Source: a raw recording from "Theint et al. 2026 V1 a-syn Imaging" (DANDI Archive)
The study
Lewy body dementias involve alpha-synuclein aggregates in cortical neurons and impaired visual perception. Thy1-jRGECO1a mice received alpha-synuclein pre-formed fibrils, which seed aggregates, or a control solution in primary visual cortex (V1), and were imaged awake through a cranial window over the following months.

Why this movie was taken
It is one of many recordings made to compare spontaneous and visually evoked activity between groups. This mouse, awake and head-fixed, faced a black screen 4 months after injection, with no visual stimulus; its group is not given. Two-photon imaging shows upper-layer V1. jRGECO1a brightens when neurons and their processes fire; it does not report aggregates. Left: fluorescence. Right: dF/F in the same field, against each pixel's 30th percentile in this clip, black 0% to white +69%; faint flickering grain is photon noise. Pixels are 1.1 µm. The clip is 59.6 s (150 frames, 0.4 s apart) cut from 3000 raw frames taken at 10 Hz. Averaging four raw frames and smoothing blur fast or small events; frames were aligned, but motion in depth and bleaching remain.

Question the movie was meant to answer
How much spontaneous activity do neurons in this field show, where and when, and how does it compare between injection groups?

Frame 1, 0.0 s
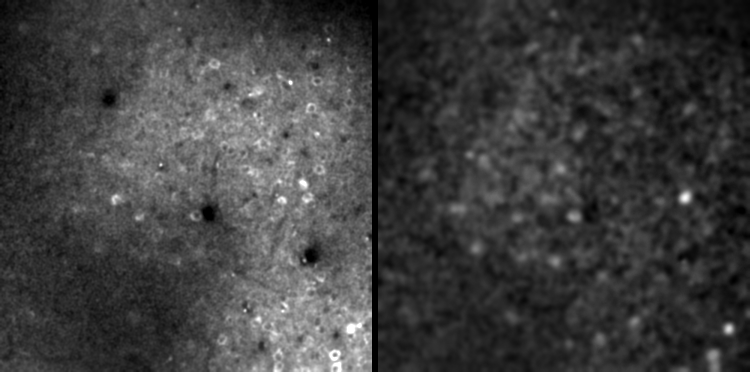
The field is a sheet of upper-layer V1, where excitatory neurons integrate thalamic, local and feedback input. Thy1-driven jRGECO1a fills many of these neurons. Their cell bodies appear as rings because the sensor is largely kept out of the nucleus, while the haze between them is neuropil, the dendrites and axons carrying the network's traffic. The round dark holes are probably vessels crossing the plane, where blood holds no sensor. When a neuron fires, calcium enters through voltage-gated channels and jRGECO1a brightens, then fades quickly as calcium is cleared: in V1 of Thy1-jRGECO1a lines the signal halves in about 0.11-0.18 s (PMC6181368). With only a black screen, activity should come mainly from internal sources such as recurrent input and arousal. The study asks whether seeded alpha-synuclein aggregation alters that activity, but this animal's group is unknown.

At the start shared activity is already under way while somatic firing is sparse. Neuropil stands about 14% above its baseline across most of the field. One ring-shaped soma, just below a persistently bright, filled cell, is about 68% above its own baseline, and two neurons near the lower right edge are raised too. A soma beside the central vessel is weakly raised, though the dark patch next to it means slight tissue movement could contribute. Resting brightness alone does not show firing, since it also reflects expression and depth.

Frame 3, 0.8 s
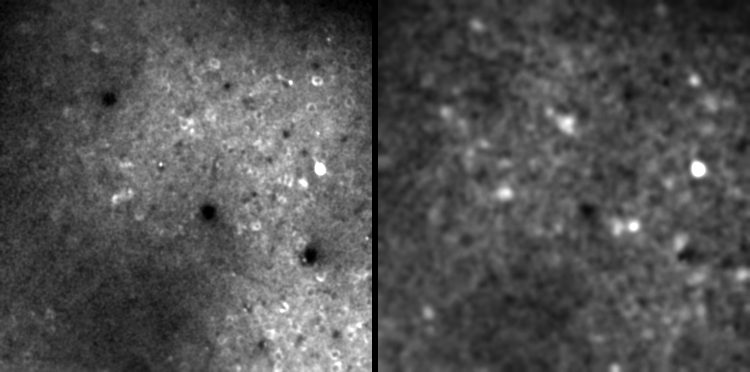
The network swings into a strong shared rise, and several neurons fire with it. Neuropil dips slightly at 0.4 s, then reaches about 23% above baseline at 0.8 s in all parts of the field, as expected if many axons and dendrites are driven at once. In other work on mouse V1, neuropil fluctuations are likewise coherent over at least 200 µm (PMC5519560).

The clearest firing is in a ring-shaped soma on the right at mid-height: it rises modestly at 0.4 s and is far above its baseline by 0.8 s, as expected if calcium from a burst of spikes accumulates. Its nucleus looks filled only because the cell is bright enough to saturate the display. Other somata and small clusters light up at the same time, including a pair just below and right of the central vessel, while the soma active at the start has faded, as calcium clearance predicts.

Many resting rings become hard to see at 0.8 s. They probably have not gone: the brighter neuropil around them lowers their contrast, while small dark gaps and steady bright specks hold theirs, so little or no depth shift is needed. Movement-linked arousal could drive such a rise, but behaviour is not shown.

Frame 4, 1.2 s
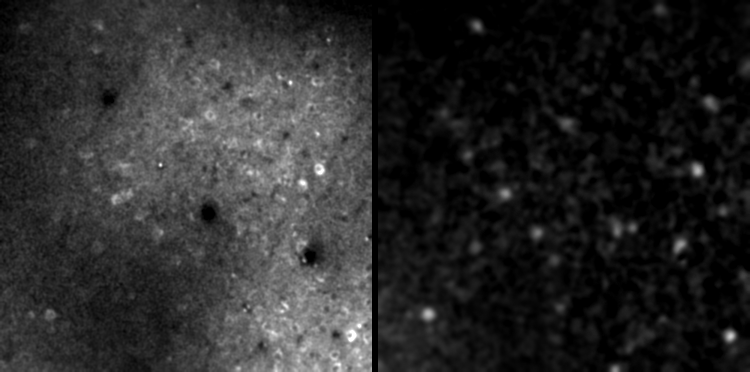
The shared brightening ends abruptly: within 0.4 s the neuropil falls from about 23% to 3% above baseline across the whole field, so the common drive has probably stopped. The speed fits the sensor: with a half-decay of 0.11-0.18 s, only about a tenth to a fifth of a signal should remain after 0.4 s. The fine structure of the tissue stays in place, so a depth shift is not needed, although a very small one cannot be excluded.

The strongly firing neuron fades to a moderate elevation and again shows a dark nucleus, as expected if its burst has ended and calcium is being cleared. The pair of small active spots nearer the central vessel also fades.

Two other somata do not follow the collapse. One at the lower left, already rising at 0.8 s, stays far above baseline, and one near the lower right edge brightens only now. Their ring contrast grows as the neuropil dims, so both are probably firing on their own schedule rather than being merely unmasked.

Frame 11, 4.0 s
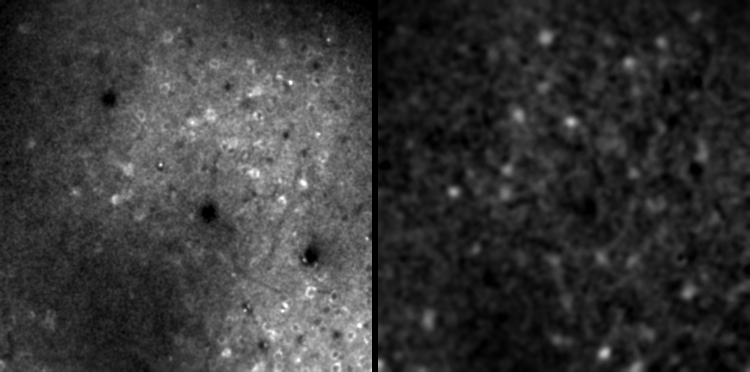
The network passes from a quiet spell with isolated firing into another brief shared rise. Neuropil falls to its lowest level yet at 2.0 s, so shared input is probably weak. Single neurons still fire: a ring-shaped soma at the upper right peaks at 1.6 s and is gone by 2.4 s, and another at the lower right flares strongly at 2.4 s, stays high at 2.8 s, is moderate at 3.2 s and near baseline by 3.6 s. That outlasts one short transient, so the second neuron probably kept spiking for about half a second before calcium was cleared. The lower-left soma raised at 1.2 s fades slowly over the same period.

From 3.2 s neuropil climbs to about 10% above baseline, and several scattered somata brighten at 3.6 s. At least one, above the central vessel, remains bright at 4.0 s. Common input, perhaps arousal-related, could recruit them. The neuron that fired strongly at 0.8 s does not join in and sinks below its own baseline; because that baseline includes periods when it was firing, silence alone can explain this.

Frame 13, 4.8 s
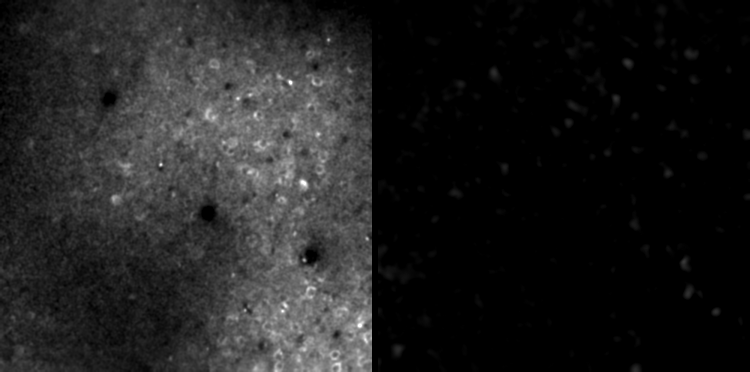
The network's shared rise ends, and almost the whole field drops to or below its own baseline. The rise lasted only about a second. Neuropil eases to about 6% at 4.4 s, then falls to -4% by 4.8 s, as expected if common synaptic and axonal drive stops and calcium is cleared between frames. Resting rings stay visible and even sharpen as the haze between them dims, so the tissue has probably stayed at the same depth.

Firing candidates come and go within the decline. The soma above the central vessel is nearly back to baseline by 4.4 s, whereas one far to its left stays raised until then. A cell cut by the bottom edge begins to rise at 4.0 s, flares strongly at 4.4 s and has faded by 4.8 s, which fits a short burst and rapid clearance. By 4.8 s almost no soma is active, so somatic firing and neuropil fall together. The bright, filled cell between the central and right-hand vessels remains conspicuous without a comparable rise, so its brightness probably reflects resting fluorescence rather than new spikes.

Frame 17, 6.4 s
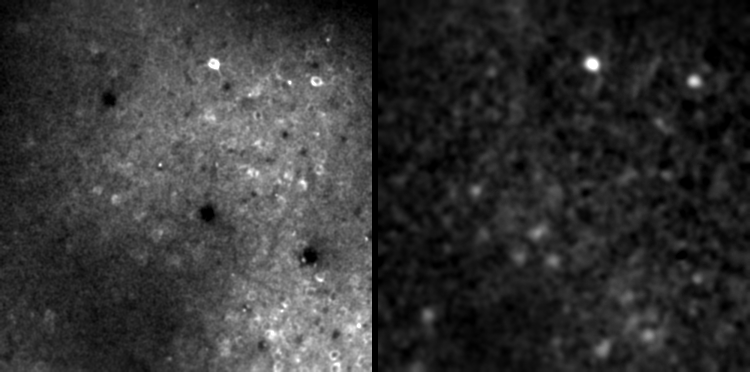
Single neurons fire one after another as neuropil recovers, and two neurons then fire strongly together. Neuropil rises first in the upper field at 5.2 s, reaches the lower right by 5.6 s, eases at 6.0 s and climbs to about 9% in every quadrant at 6.4 s. A soma below and left of the central vessel flares at 5.2 s and fades by 6.0 s. Another, up and right of that vessel, builds to a peak at 5.6 s, then declines to near baseline by 6.4 s, as calcium accumulation and clearance would predict.

At 6.4 s, two neurons in the upper right half of the field, about 115 µm apart, jump far above baseline. Both were already visible as resting rings, so bursts of spikes are the best explanation; shared input could time them together, but one coincidence cannot show it.

Neuropil and several weaker clusters rise at the same moment, which supports a common drive. The persistently bright, filled cell does not change, and the fine structure of the tissue holds.

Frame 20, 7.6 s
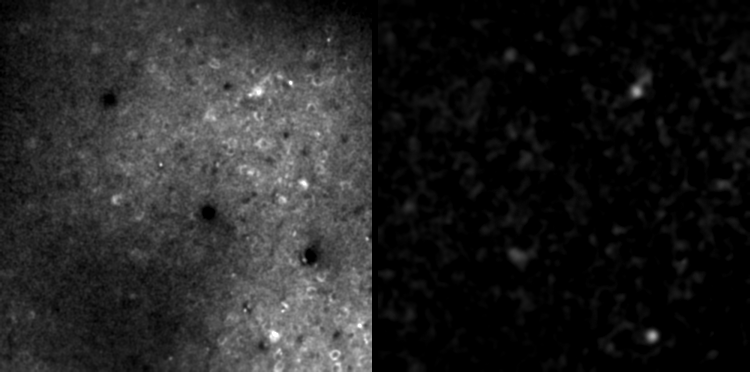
Several neurons finish firing as the shared neuropil signal collapses, leaving the network sparse again. The two neurons that flared together fade through 6.8 s to near baseline by 7.2 s. Their rings stay visible throughout, which strengthens the reading of paired bursts followed by calcium clearance.

Other cells join as that pair fades. A soma at the bottom-left edge peaks strongly at 6.8 s, remains moderately raised at 7.2 s and is gone by 7.6 s, while one below and left of the central vessel, which had faded at 6.0 s, bursts again at 6.8 s and then declines more slowly. At the lower right, a soma is bright at 6.8 s, dims at 7.2 s and rises again at 7.6 s, while a filled cluster near the upper right stays raised throughout. Both are raised at 7.6 s against neuropil at its baseline, so continued or renewed spiking is likely.

Neuropil peaks at about 11% at 6.8 s, then drops to 2% within 0.4 s and to baseline by 7.6 s. Waning synaptic and axonal drive can account for that pace, and resting rings remain in view.

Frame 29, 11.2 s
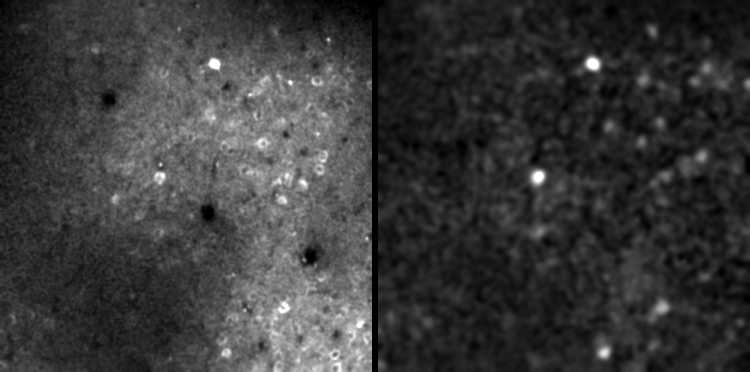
The network swings through a second sparse spell into strong firing, and some of the same neurons fire again. The two cells active at 7.6 s have faded by 8.0 s, as expected when calcium is cleared after a burst. At 8.8 s neuropil rises briefly and the same two upper neurons that flared together at 6.4 s are far above baseline together once more. That repeat makes shared input or a connection between them more likely than chance.

From 9.2 to 10.0 s neuropil sits 8-10% below baseline and almost every soma is quiet, so shared drive and firing fail together. Neuropil recovers to about 6% throughout the field by 10.8 s, when a cluster of upper-right and right-hand somata rises, and reaches 11% at 11.2 s.

At 11.2 s the top soma of the pair fires again, more strongly, whereas its partner is only weakly raised, so the two are not locked together. A soma up and left of the central vessel is modest at 8.8 s and intense now; its ring is faint at rest, as expected of a cell with little resting calcium or sensor, so spiking is the simplest explanation.

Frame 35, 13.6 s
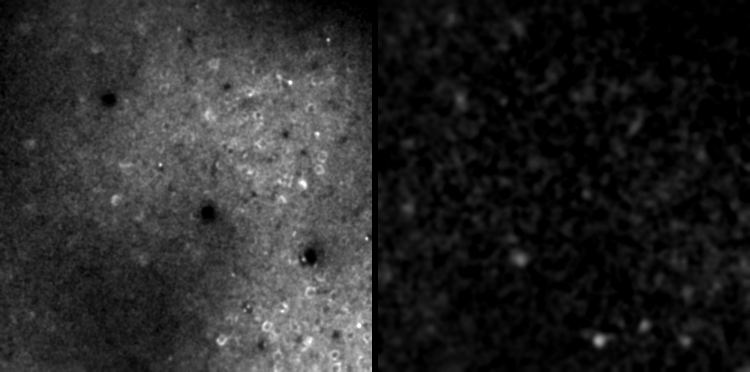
The strong episode breaks up into brief, staggered firing, and the network ends with only a few raised cells. The top soma falls most of the way to baseline by 11.6 s while its ring stays visible, as rapid calcium clearance after a burst predicts. The neuron up and left of the central vessel stays intense at 11.6 s, is much weaker by 12.0 s and fades to its faint resting state by 13.2 s. Other somata on the right and near the lower right corner fire at 11.6 s, so cells are recruited in turn rather than all at once.

Neuropil recovers to about 12% at 12.4 s as an upper-right soma, one of the earlier pair, flares without its partner. That cell's ring is visible before and after, and it is only modestly raised by 12.8 s, making a short burst likely.

Neuropil eases to 9% and then falls to about 3% by 13.6 s, as shared activity wanes. A bottom soma rises at 13.2 s and remains raised against this dimmer background; it lies about 15 µm from the bottom cell active at 11.2 s, so it is probably a different neuron.

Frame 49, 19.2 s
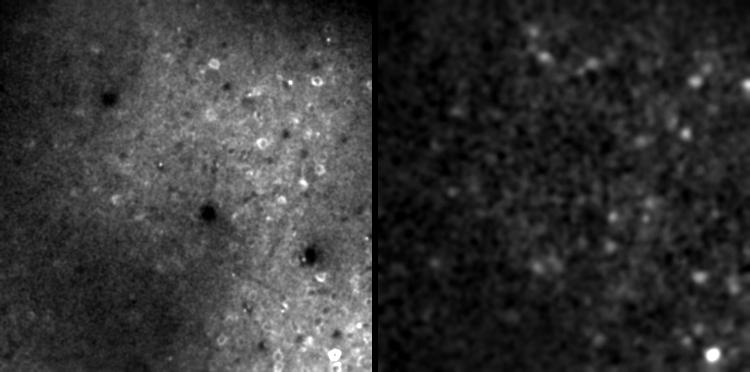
The network keeps up a low level of shared activity for about two seconds, then falls abruptly into its deepest silence so far and recovers. At 14.0 s the top soma of the upper pair and the soma below and left of the central vessel both fire strongly. Neuropil then hovers at 5-9% through 16.0 s, drops to 2% at 16.4 s and to about 11% below baseline at 16.8 s, stays low until 18.0 s and is back at 9% by 19.2 s. Resting rings stand out more sharply in the trough, so the loss is in the haze of axons and dendrites rather than in focus.

Local firing accompanies the raised phase. The bottom soma is raised from 14.4 s and bursts hardest at 16.0 s, too long for one brief burst, so it probably kept spiking. The mid-right soma fires at 14.8 s and several right-hand cells at 15.2 s. In the trough almost no soma is active; one on the right is modestly raised at 17.2 s.

By 19.2 s a lower-right soma jumps far above baseline; its resting ring was visible beforehand, making intense spiking likely. The upper pair is raised together at 18.8 s, and a right-edge cell flares at 19.2 s, so the recovering shared drive may recruit them.

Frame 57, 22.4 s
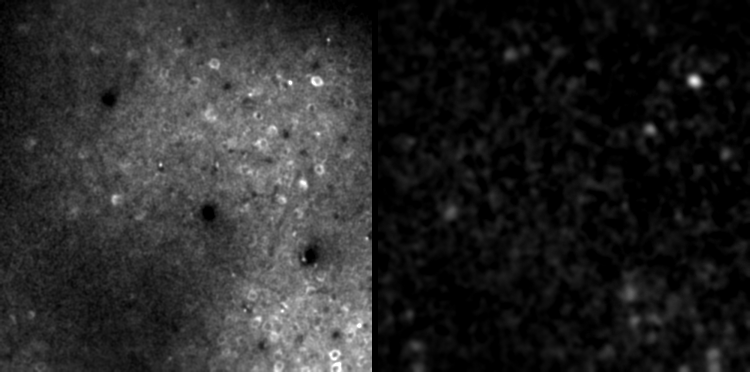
The network keeps cycling through brief shared rises while individual neurons fire on their own schedules. Neuropil falls by 19.6 s, most in the upper left, rises to 11% at 20.4 s, eases through 7% to 4% by 21.6 s, rises again to 9% at 22.0 s and is down to 3% at 22.4 s. Each swing fits common drive switching on and off within about a second.

The lower-right soma falls by 19.6 s, then fires strongly again from 21.2 to 21.6 s and declines by 22.4 s, with its ring visible throughout, so repeated bursting is likely. The bottom soma that burst at 16.0 s rises modestly at 20.4 s, peaks at 20.8 s and fades through 21.2 s, a clear burst followed by calcium clearance. A third soma, close to the lower-right one, peaks alongside its second burst; local shared input is possible.

At the 20.4 s rise an upper cell and a cell at the lower left edge flare, and both fade over the next frames, the lower-left one more slowly. At 22.4 s an upper-right ring jumps well above baseline against dim neuropil, making spiking there likely.

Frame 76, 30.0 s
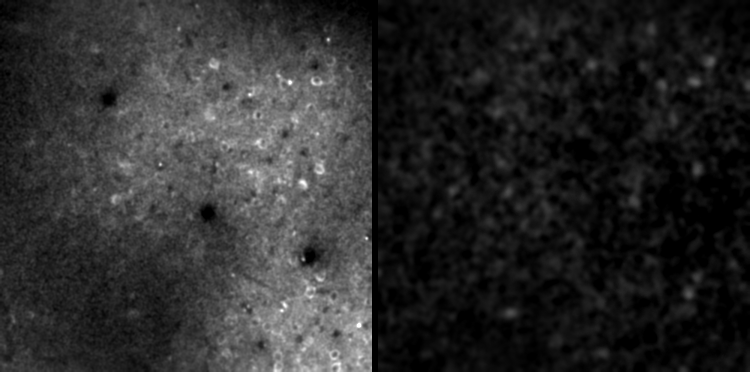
The network passes from isolated bursts through a series of deep lulls into patchy, mostly weak activity. The upper-right neuron that fired at 22.4 s is near baseline by 23.6 s with its ring still visible, as expected when calcium is cleared. A lower-right soma is far above baseline at 23.6 s, dips with the neuropil at 24.0 s and is high again at 24.8 s, so it probably burst twice.

Neuropil sinks to about 9% below baseline at 24.0 and 25.2 s and to 7% below at 26.4 s, and almost no soma is active then, so shared drive is probably weak; resting rings remain sharp. Recovery is uneven. At 27.6 s neuropil and several somata rise on the right, and at 28.0 s a short rise to 8% brings firing in scattered cells, including strong ones in the lower right. By 28.8 s the upper field is quiet and weak neuropil signal lies lower, which local inputs could produce.

At 30.0 s neuropil is raised by about 5% over much of the field, but no cell fires strongly.

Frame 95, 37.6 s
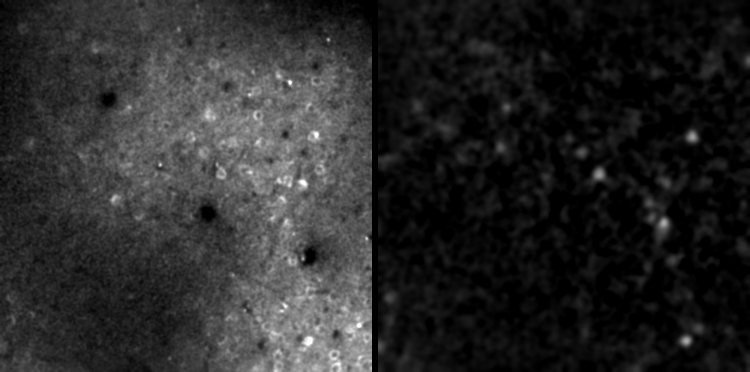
The network passes through a mild lull and two shared rises, with different neurons bursting at each stage. From 30.8 to 31.2 s two right-hand somata, one at mid-height and one in the lower corner, are far above baseline as neuropil eases from 8% to 6%; both are near baseline by 32.4 s, consistent with bursts and calcium clearance. Neuropil then falls to about baseline, and a cell some 28 µm below and left of the central vessel's centre fires at 32.0 and 32.4 s, well clear of the vessel edge.

Neuropil is broadly raised at 33.6 and 34.0 s, dips at 34.8 s and rises again at 35.2 and 35.6 s. At 36.4 s the upper pair fires together: the top soma, already raised at 35.2 s, is brighter still, its upper-right partner joins it strongly, and the mid-right soma is moderately active. All three had resting rings, so spiking is likely and shared input possible.

At 37.2 s these have faded and two other right-hand somata, one at mid-height and one at the lower right, take over strongly while neuropil is only 2% up. Both are still raised at 37.6 s, when another ring near the central vessel appears, so activity probably does pass from one set of cells to the next.

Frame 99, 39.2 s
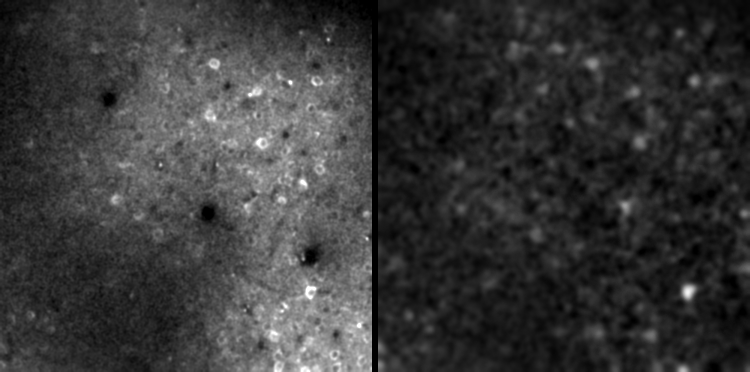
The network drops into a lull, then swings back into a broad shared rise within about a second. By 38.0 s the scattered cells bright at 37.6 s have mostly faded; the lower-right soma and the ring near the central vessel sink to their faint resting level, as calcium clearance after a burst predicts. At 38.4 s neuropil is about 5% below baseline, with one right-hand soma slightly raised.

A soma just below the right-hand vessel rises at 38.8 s, while neuropil is still dim, and is far above baseline at 39.2 s with a dark nucleus. This stepwise build-up suggests calcium accumulating over repeated spikes. At 39.2 s neuropil jumps to about 11% across the field, and several upper rings visible beforehand, including the upper pair, rise modestly with it. Shared input probably recruits them: the jump is fast, but the tissue's fine structure is unchanged.

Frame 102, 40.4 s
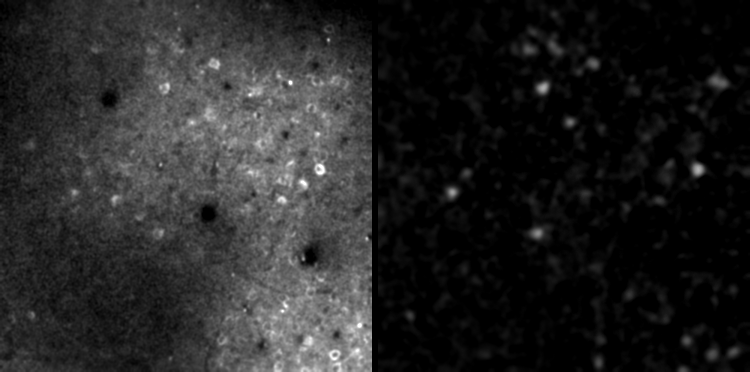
The shared rise lasts less than a second, and firing then continues in scattered neurons against quiet neuropil. Neuropil is still about 8% up at 39.6 s, drops to 2% by 40.0 s and is at baseline by 40.4 s, as common input wanes.

An upper soma, already a faint ring, jumps far above baseline at 39.6 s, falls by 40.0 s and is moderately raised again at 40.4 s, so a burst followed by renewed spiking is likely. A mid-height right-hand soma, whose ring was visible beforehand, rises strongly at 40.0 s and stays high at 40.4 s as its surroundings dim, which is good evidence for continued firing. A lower-right soma below and left of the right-hand vessel flares at 40.0 s. Two somata left of the central vessel, one of them below it, are raised by 40.4 s.

The soma below the right-hand vessel falls sharply by 39.6 s and is near its resting level by 40.0 s. With this sensor's fast decay, clearance after its last spikes is enough to explain that.

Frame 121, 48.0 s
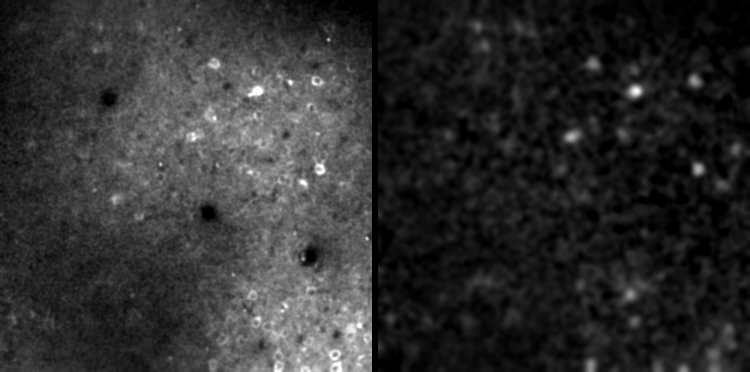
The network drops into a lull, recovers only weakly, falls silent at 46.8 s and then ends with several neurons raised together. A cell just above the central vessel bursts at 41.2 s, and the scattered cells active before have faded by 41.6 s. Neuropil is 6-7% below baseline at 42.0-42.4 s with almost no somatic firing. At 42.8 s a group of lower cells is active while neuropil is weak; the strongest, at the bottom, is still bright at 43.2 s. At 44.0 s one soma near the lower right edge is bright and filled, probably from spiking.

Neuropil stays within a few percent of baseline until 46.0 s, then plunges to about 11% below it at 46.8 s. Resting rings keep their contrast there, so this is probably a true pause in shared activity.

Recovery brings firing. The top soma of the upper pair bursts strongly at 47.6 s with its partner modestly raised. At 48.0 s a filled upper-right cell is strongest; it also rose at 43.6-44.0 and 45.2 s, so it bursts repeatedly. The mid-right soma is active again too, after a quiet spell in which its ring dimmed.

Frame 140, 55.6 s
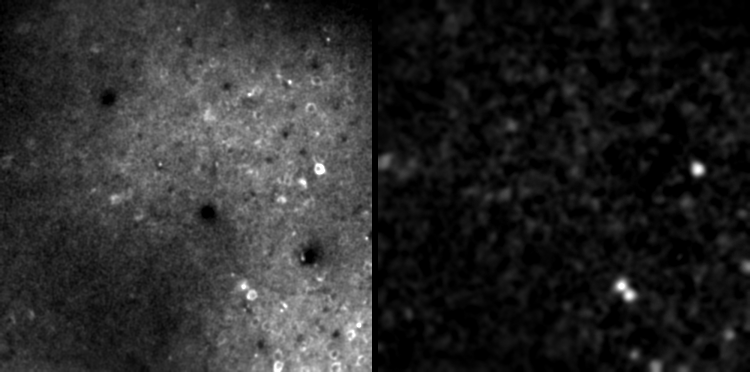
One neuron on the right at mid-height carries the most convincing firing here, bursting twice while shared activity rises and falls around it. It is moderate at 48.0 s, reaches the top of the display range by 48.4 s and stays near it until 50.4 s, so it probably keeps spiking for two seconds. It is near baseline by 52.0 s, then climbs again to high levels from 54.4 to 55.6 s. Its ring stays visible between bursts, as repeated spiking with calcium clearance predicts.

Neuropil swings between about -1% and 9%: it is up at 50.4 s, low at 50.8 s, up at 51.6 s, near baseline at 53.2 s and back to 8% at 53.6 s. A bright spot near the lower right edge, one soma or a touching pair, is strong from 48.4 to 49.6 s and again from 52.4 to 53.2 s. The second bout outlasts the fall in neuropil, so it does not simply follow the shared signal.

Below and left of the right-hand vessel, one soma peaks at 54.4 s and stays raised, and its immediate neighbour matches it by 55.6 s. Both change over several frames and the neighbour had already fired at 52.4 s, so spiking is likely; common or mutual drive could bring them together.

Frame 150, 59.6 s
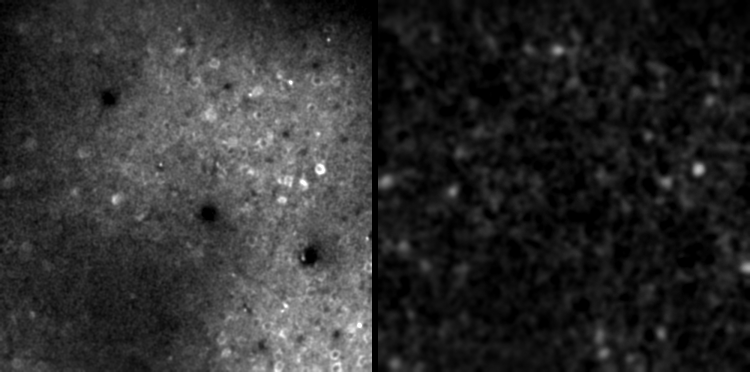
The network drops through one last, shallow trough, then recovers into a brief cluster of firing led by the mid-right neuron. As that neuron's burst ends at 56.0 s, a filled upper-right cell flares. By 56.8 s the mid-right neuron is near baseline and neuropil is about 4% below its own. The neuron then builds from 57.6 s to a strong burst at 58.4-59.2 s, and by 59.6 s it is only moderately raised and its dark nucleus shows again. Its ring persists throughout, so this is probably its third burst in twelve seconds.

Several upper somata, the top one included, brighten with it at 58.8 s as neuropil climbs to 8%, and largely fade by 59.6 s. Spiking is likely, and shared input could time the group. Another upper soma, bright at 56.4 s, stays raised into the trough, and a right-edge cell flares at 58.0 s.

The neighbouring pair below the right-hand vessel fades over 56.0-56.4 s, one cell sooner than the other, as separate bursts with calcium clearance would.

Overall, firing is sparse and staggered, with some neurons bursting repeatedly. With group unknown, this clip cannot show an alpha-synuclein effect.

